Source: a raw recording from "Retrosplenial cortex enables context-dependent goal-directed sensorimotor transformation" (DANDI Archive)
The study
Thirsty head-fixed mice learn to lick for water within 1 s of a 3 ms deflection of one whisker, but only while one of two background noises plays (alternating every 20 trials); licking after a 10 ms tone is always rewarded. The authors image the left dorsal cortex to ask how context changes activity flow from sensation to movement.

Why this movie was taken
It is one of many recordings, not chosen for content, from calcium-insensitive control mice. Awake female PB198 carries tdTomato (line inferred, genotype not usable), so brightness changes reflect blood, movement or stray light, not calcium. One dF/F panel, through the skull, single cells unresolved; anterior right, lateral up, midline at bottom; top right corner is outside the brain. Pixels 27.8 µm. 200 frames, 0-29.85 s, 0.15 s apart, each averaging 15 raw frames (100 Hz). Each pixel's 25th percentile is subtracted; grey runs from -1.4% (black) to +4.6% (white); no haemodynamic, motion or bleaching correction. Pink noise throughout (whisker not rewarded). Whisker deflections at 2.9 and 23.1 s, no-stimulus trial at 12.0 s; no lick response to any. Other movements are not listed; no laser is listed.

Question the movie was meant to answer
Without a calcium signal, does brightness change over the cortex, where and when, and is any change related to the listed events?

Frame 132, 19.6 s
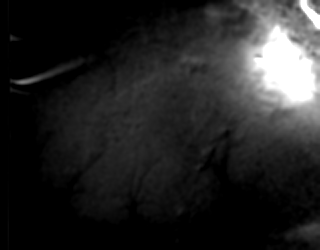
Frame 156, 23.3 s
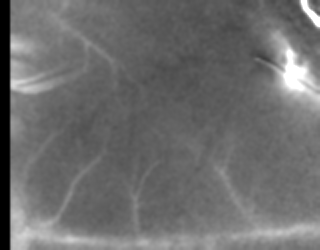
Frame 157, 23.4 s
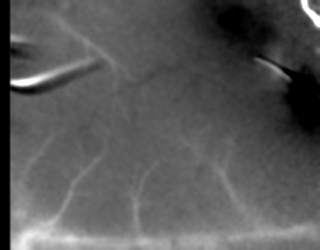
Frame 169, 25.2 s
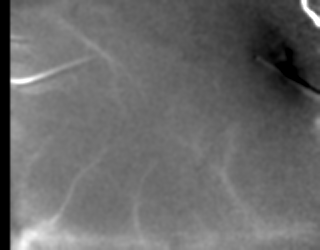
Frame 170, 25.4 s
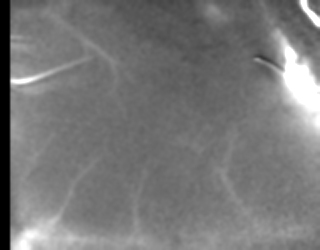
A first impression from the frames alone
After the strongest movement, a central arterial-looking tree darkens and then the veins brighten, with opposite sign. Seen: central branches darken from about 20.9 s and are clear at 21.3-22.9 s. A separate tree draining to the midline goes from dark (20.4 s) to bright (complete by 22.1 s), stays bright through the lighting swing at 23.4 s and is almost gone by 26.6 s. Established: extra haemoglobin dims tdTomato light, and movement commonly dilates cortical arteries in awake mice. Inference: arteries gain blood while veins lose blood or carry better-oxygenated blood. One lighting change or rigid shift would not easily give two interleaved trees opposite signs for seconds. In a one-wavelength control this could look like a structured calcium-like signal.

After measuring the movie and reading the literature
Artery-like branches dim, then veins brighten, once
After one sudden disturbance in a mouse whose fluorescent label cannot report brain activity, artery-like branches dimmed for about two seconds and, about half a second later, draining veins brightened, most likely because blood flow to the cortex rose.

What counts against a general claim comes first. The full sequence follows 1 of 7 brightness disturbances detected in four tdTomato movies and is absent as a full pair from all five other movies opened. Movement was not recorded here, and oxygenation, arterial identity and focus cannot be tested with one wavelength and no depth series.

Within this movie the sequence is real. After a disturbance at 19.6-20.1 s, a central tree entering from lateral cortex darkened to about -0.2% between 21.3 and 21.9 s and recovered by 25.2 s. The tree draining to the midline brightened to +0.50% at 22.5 s and faded by about 27 s. The bright tree lagged two dark branches by 0.45 s (0.3-0.6 s). The same dark branches never exceeded -0.042% in 24 earlier windows, against -0.12 to -0.25% here.

Displacement occurred but had ended: paired-edge asymmetry reached 0.23 in frames 131-137 and was at most 0.05 in frames 146-150. I do not interpret the early dark phase of the veins. Light is harder to dismiss in full. Vein contrast follows cortical brightness in frames 1-120 (r=0.83), and the dark tree's recovery does so during the event (r=0.76). Yet after that earlier relation is removed the signs remain opposite, -0.22 and +0.42%.

The other movies help only in part. In a second mouse (270) a similar dark tree appears (-0.18 to -0.24%, p=0.002-0.004), but its veins were bright beforehand, fell with the branches, one even turning dark, then recovered. In the same mouse (363) veins brightened by up to 0.5%, while the central branches mostly did not darken and one rose.

The best account, about 70%, is an ordinary rise in blood flow: arteries hold more blood, then veins carry blood that absorbs less red light. Better oxygenation fits the optics, but reduced venous blood is a live alternative. Focus change across depths and changing light remain minor rivals. Frame averaging and baseline subtraction could not create the opposite time courses.

The passages read in the source paper do not report this; its analysis covers 120 ms after stimuli. The closest opened work, PMC11931294, measured vessel-specific responses to locomotion in thousands of events, with an early venous fall before the arterial rise; PMC12119086 showed haemodynamic occlusion of GFP. What remains is one example in a red control: a caution for uncorrected signals seconds after a disturbance, not a new vascular response.

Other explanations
(1) Shift or deformation: about 5% for the late opposite signs. For: embossed edges in frames 128-137. Against: asymmetry at most 0.05 when contrast peaks. (2) Focus or depth change: about 10%. Vessels at similar depth should change with the same sign; vessels at different depths need not. Not testable without raw images at several depths. (3) Changing light, alone or with blood: about 10%. For: vein contrast follows brightness at other times (r=0.83); dark-tree recovery does during the event (r=0.76). Against: signs stay opposite after brightness is regressed out, and vein contrast is unrelated to brightness in frames 143-178 (r=0.07). (4) Within the blood account, less venous blood instead of more oxygen: about 30%. PMC11931294 reports an early total-haemoglobin fall in draining veins, but before the arterial rise; here veins brighten after the arteries darken. One wavelength cannot decide. (5) Listed stimuli: the 23.1 s deflection comes after the sequence began; no pair followed the trials at 2.9 or 12.0 s.

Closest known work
Nearest, PMC11931294 (opened): awake mice, measured locomotion, reflectance; artery total haemoglobin rises most and fastest, midline draining vein first falls. Same: vessel types respond differently and with opposite initial signs. Differs: thousands of locomotion events, several wavelengths, and the vein fall precedes the arterial rise. PMC12119086 (opened): GFP signals of about 1% at locomotion onset from haemodynamic occlusion, related inversely to vessel size. PMC8802326 (opened): brief twitches drive blood-volume changes; arteries peak within seconds, veins dilate over tens of seconds. PMC9010417 (opened): locomotion haemodynamics. PMC11177117 (opened): red-indicator widefield with separate haemoglobin channels. PMC7556878 and PMC6893036 (not opened, abstracts): locomotion dilates arteries and raises oxygenation. Left as new: one example of the opposite-sign pair within a single-wavelength red control.

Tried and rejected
Automatic dark-tree mask caught the shadow of a bright streak; replaced by traces. First random-trace null included saturated and border regions and gave p about 0.05-0.13; replaced by clean central cortex. Earlier lag of 0.15-1.05 s used a 3-frame running mean and A4; replaced by 0.3-0.6 s unsmoothed without A4. 270 as a full repeat: rejected, its veins were bright beforehand and no disturbance passed the threshold. 363 as a full repeat: rejected. A claim that the pair regularly follows large disturbances: rejected, 1 of 7. The threshold misses some visible disturbances (270 at 18-19 s; 363 after 3.6 s continues to about 5.4 s), so 1 of 7 is a count of detected jumps, not of movements. 273 was registered to 270 at r=0.73 only.
Could processing produce it? Each frame averages 15 raw frames, which blurs fast movement and limits timing to 0.15 s; the per-pixel percentile subtraction fixes the zero level but is constant in time, so it cannot create opposite time courses; clipping was excluded; 0.8 px smoothing widens profiles. There is no depth projection by software, but widefield imaging sums depth. The 30 s excerpt leaves one event.

